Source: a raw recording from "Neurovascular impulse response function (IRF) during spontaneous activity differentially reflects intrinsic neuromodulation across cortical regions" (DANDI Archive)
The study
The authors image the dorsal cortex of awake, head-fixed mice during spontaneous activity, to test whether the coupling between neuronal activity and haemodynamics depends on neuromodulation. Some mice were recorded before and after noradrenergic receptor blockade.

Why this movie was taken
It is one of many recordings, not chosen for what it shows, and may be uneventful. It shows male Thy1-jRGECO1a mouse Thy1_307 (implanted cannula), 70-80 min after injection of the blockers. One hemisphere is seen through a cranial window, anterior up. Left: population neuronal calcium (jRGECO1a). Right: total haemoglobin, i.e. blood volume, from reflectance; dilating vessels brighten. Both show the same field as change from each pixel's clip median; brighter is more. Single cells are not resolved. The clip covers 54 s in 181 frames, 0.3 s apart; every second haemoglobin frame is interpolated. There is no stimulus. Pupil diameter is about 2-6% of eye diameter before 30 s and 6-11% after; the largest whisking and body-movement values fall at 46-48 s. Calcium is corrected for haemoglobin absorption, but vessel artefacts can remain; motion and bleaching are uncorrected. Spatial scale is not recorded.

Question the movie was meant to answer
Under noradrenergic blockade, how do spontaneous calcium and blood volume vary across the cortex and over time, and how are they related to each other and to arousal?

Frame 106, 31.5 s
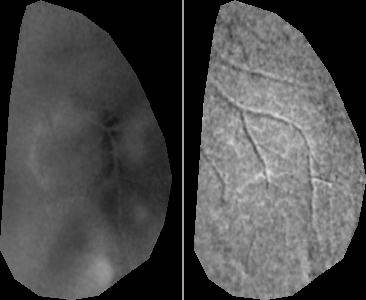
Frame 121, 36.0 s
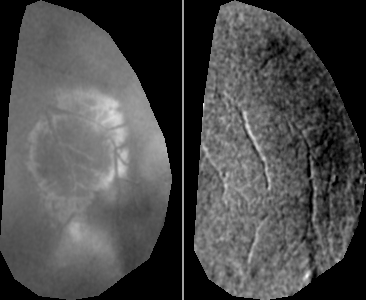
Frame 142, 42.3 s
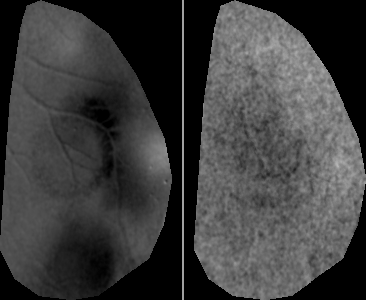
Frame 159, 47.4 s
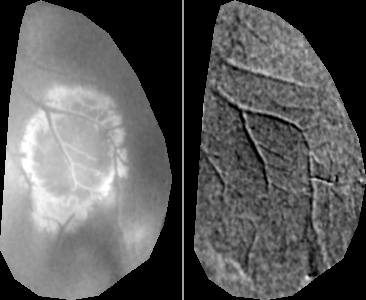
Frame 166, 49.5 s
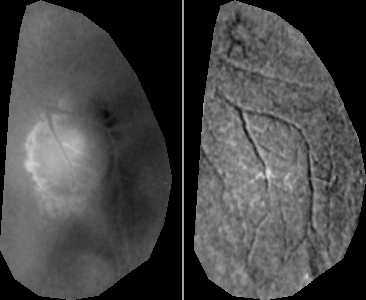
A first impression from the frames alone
Dilation seems to start distally and reach the medial trunk later, which then outlasts the branches. Seen: brightening begins near the same distal node at about 30.6-31.5 s and again at 49.2-49.5 s. In the second event the branches spread by 50.4 s, the medial trunk joins at about 50.7 s, and the trunk is the clearest remaining vessel at 53.7-54.0 s. The opening event also leaves a medial trunk at 4.5 s. Established: vasodilation can be conducted upstream along endothelium and muscle. Inference: the node may be a repeatable entry point for conducted dilation that persists under noradrenergic blockade. A trunk with more blood could also simply give a larger, longer detectable signal.

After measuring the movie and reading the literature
Brain artery branches widened before their trunk, once
In one of five spontaneous events that could be timed in one awake mouse, small surface artery branches clearly filled with blood about a second before the trunk they join, but in another event the trunk came first and in three the order could not be told reliably.

Cortical arteries widen after nearby neurons become active, and widening is known to run upstream towards the feeding vessel. The first reader proposed that this happened repeatedly here from one distal node under noradrenergic blockade, with the trunk staying dilated longest. The counts do not support a rule: of five events that could be timed in this mouse, the trunk was clearly later in one, earlier in one and unresolved in three. Conduction along the vessel wall was not perturbed, so mechanism is untested.

The one clear event is real. Motion dominates vessel contrast and was removed; only non-interpolated frames, 0.6 s apart, were used. At 49.8 s the distal branch had risen 0.70 uM while the inner trunk had risen 0.19 and its medial part was at -0.50. Half-rise came 1.47 s later in the trunk (0.36-1.81 s), and 1.16 s later without motion removal. Display clipping begins later, at 51.0 s, but could distort half-rise, so fixed thresholds were tested: lags of 0.80-1.54 s, all above zero; no placebo pair in vessel-free tissue crossed (0 of 3000). Smoothing and median subtraction should act alike on both sites and are unlikely to create an order (inference). This clip was not chosen for the event, but the event was picked after viewing.

Calcium beside the trunk rose in the same frames as beside the branch, slightly ahead, so later local activity does not explain the lag; its size cannot be compared because it is clipped. Surrounding tissue showed no lag, with a wide interval (0.14 s, -0.93 to 1.25).

Against the reading: the node's lead is unresolved and an upper arc is as early; the middle event shows no resolved lag; the trunk outlasted branches in one of two testable events. In another clip under blockade the trunk led by 1.06 s in event A, although calcium rose together at both sites; event B leaned the original way but depended on threshold; the baseline event was unresolved. Anterior-lateral cortex was bright during the reversal, but cause is untested. Arterial identity is inferred; the trunk shares a component with a vein.

The likeliest account is ordinary functional hyperaemia, perhaps with upstream conduction; unequal local dilation speeds remain possible. Retrograde pial dilation in awake mice is published (PMC7481125). What remains is one spontaneous example under blockade and one reversal, in one mouse. Dependence on noradrenaline cannot be judged. The record does not mention vessel-level timing; the full paper was not found.

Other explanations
1. Separate local responses of unequal speed, without conduction. For: surround blood volume is smaller beside the trunk (about 1.0 vs 2.0 uM), and the proportions could suit a weaker drive. Against: surround half-rise shows no lag between the two sites (0.14 s [-0.93, 1.25]), though the interval is too wide to decide. Calcium size cannot be compared: at its maximum 95% of branch and 68% of trunk pixels are display-clipped. About 25%; not excluded.
2. Passive, noise or detection effects: trunk is at -0.50 at 49.8 s, sampling is 0.6 s, event selected after viewing. Against: order holds at three absolute thresholds and on raw data; 0 of 3000 placebo pairs cross. About 10%.
3. Trunk is a vein filling late. For: shares PC4 with the central vein. Against: continuous with early branches, weak motion edges, leads in event A. About 5%.
4. Longer calcium near the trunk explains outlasting: half-width 3.0 vs 2.1 s at the node in the last event, but these values are also affected by clipping. Live for persistence.
5. Larger vessel gives a longer detectable signal (reader's caveat): fractions of own level argue against it in the opening event, but clipping flattens those levels and the middle event does not repeat it.
6. Fixed distal entry node: not supported; arc equally early, and trunk leads in event A.

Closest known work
NEAREST, PMC7481125 (opened): awake mice, whisker stimulus; total haemoglobin response moved from arteriole to upstream pial artery at about 1.6 mm/s, diameter wave 1.15 mm/s. Same: awake, pial artery, haemoglobin contrast, distal-to-proximal order. Differs: repeated stimulus, calibrated speed, four mice, no blockers. Left as new here: one spontaneous, single-trial example under blockade, plus one reversal.
PMC6286957 (opened): anaesthetised rat, forepaw stimulation; carbenoxolone affected pial but not penetrating-artery dilation; cites Chen et al. 2014 for distal-to-proximal dilation stopped by endothelial damage. The perturbation missing here.
PMC7935492 (abstract only): capillary endothelial TRPA1 starts retrograde signals dilating upstream arterioles.
PMC10923894 (abstract only): noradrenergic and serotonergic modulation of functional hyperaemia in awake mice; no pial conduction in the text seen.
PMC11177117 (listing only): widefield system with two fluorescence and two reflectance channels; nothing on this result in the text seen.

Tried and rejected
Whole-clip cross-correlation for trunk lag: unstable (1.71 s, block bootstrap 0.05-0.26 s). Quarter-rise times: node noise 0.5 s or more. Interpolated frames discarded. Whole-movie lag maps in five clips: descriptive only. Vein motion as sole cause of the node: rejected, it survives motion removal. Earlier statement that calcium beside the trunk is equally large: withdrawn, display clipping prevents it. Earlier statement that activity location sets the order: reduced to untested, because calcium rises together at both sites in event A. Speed not computed: no scale. 'Repeatable entry node' rejected as unsupported.

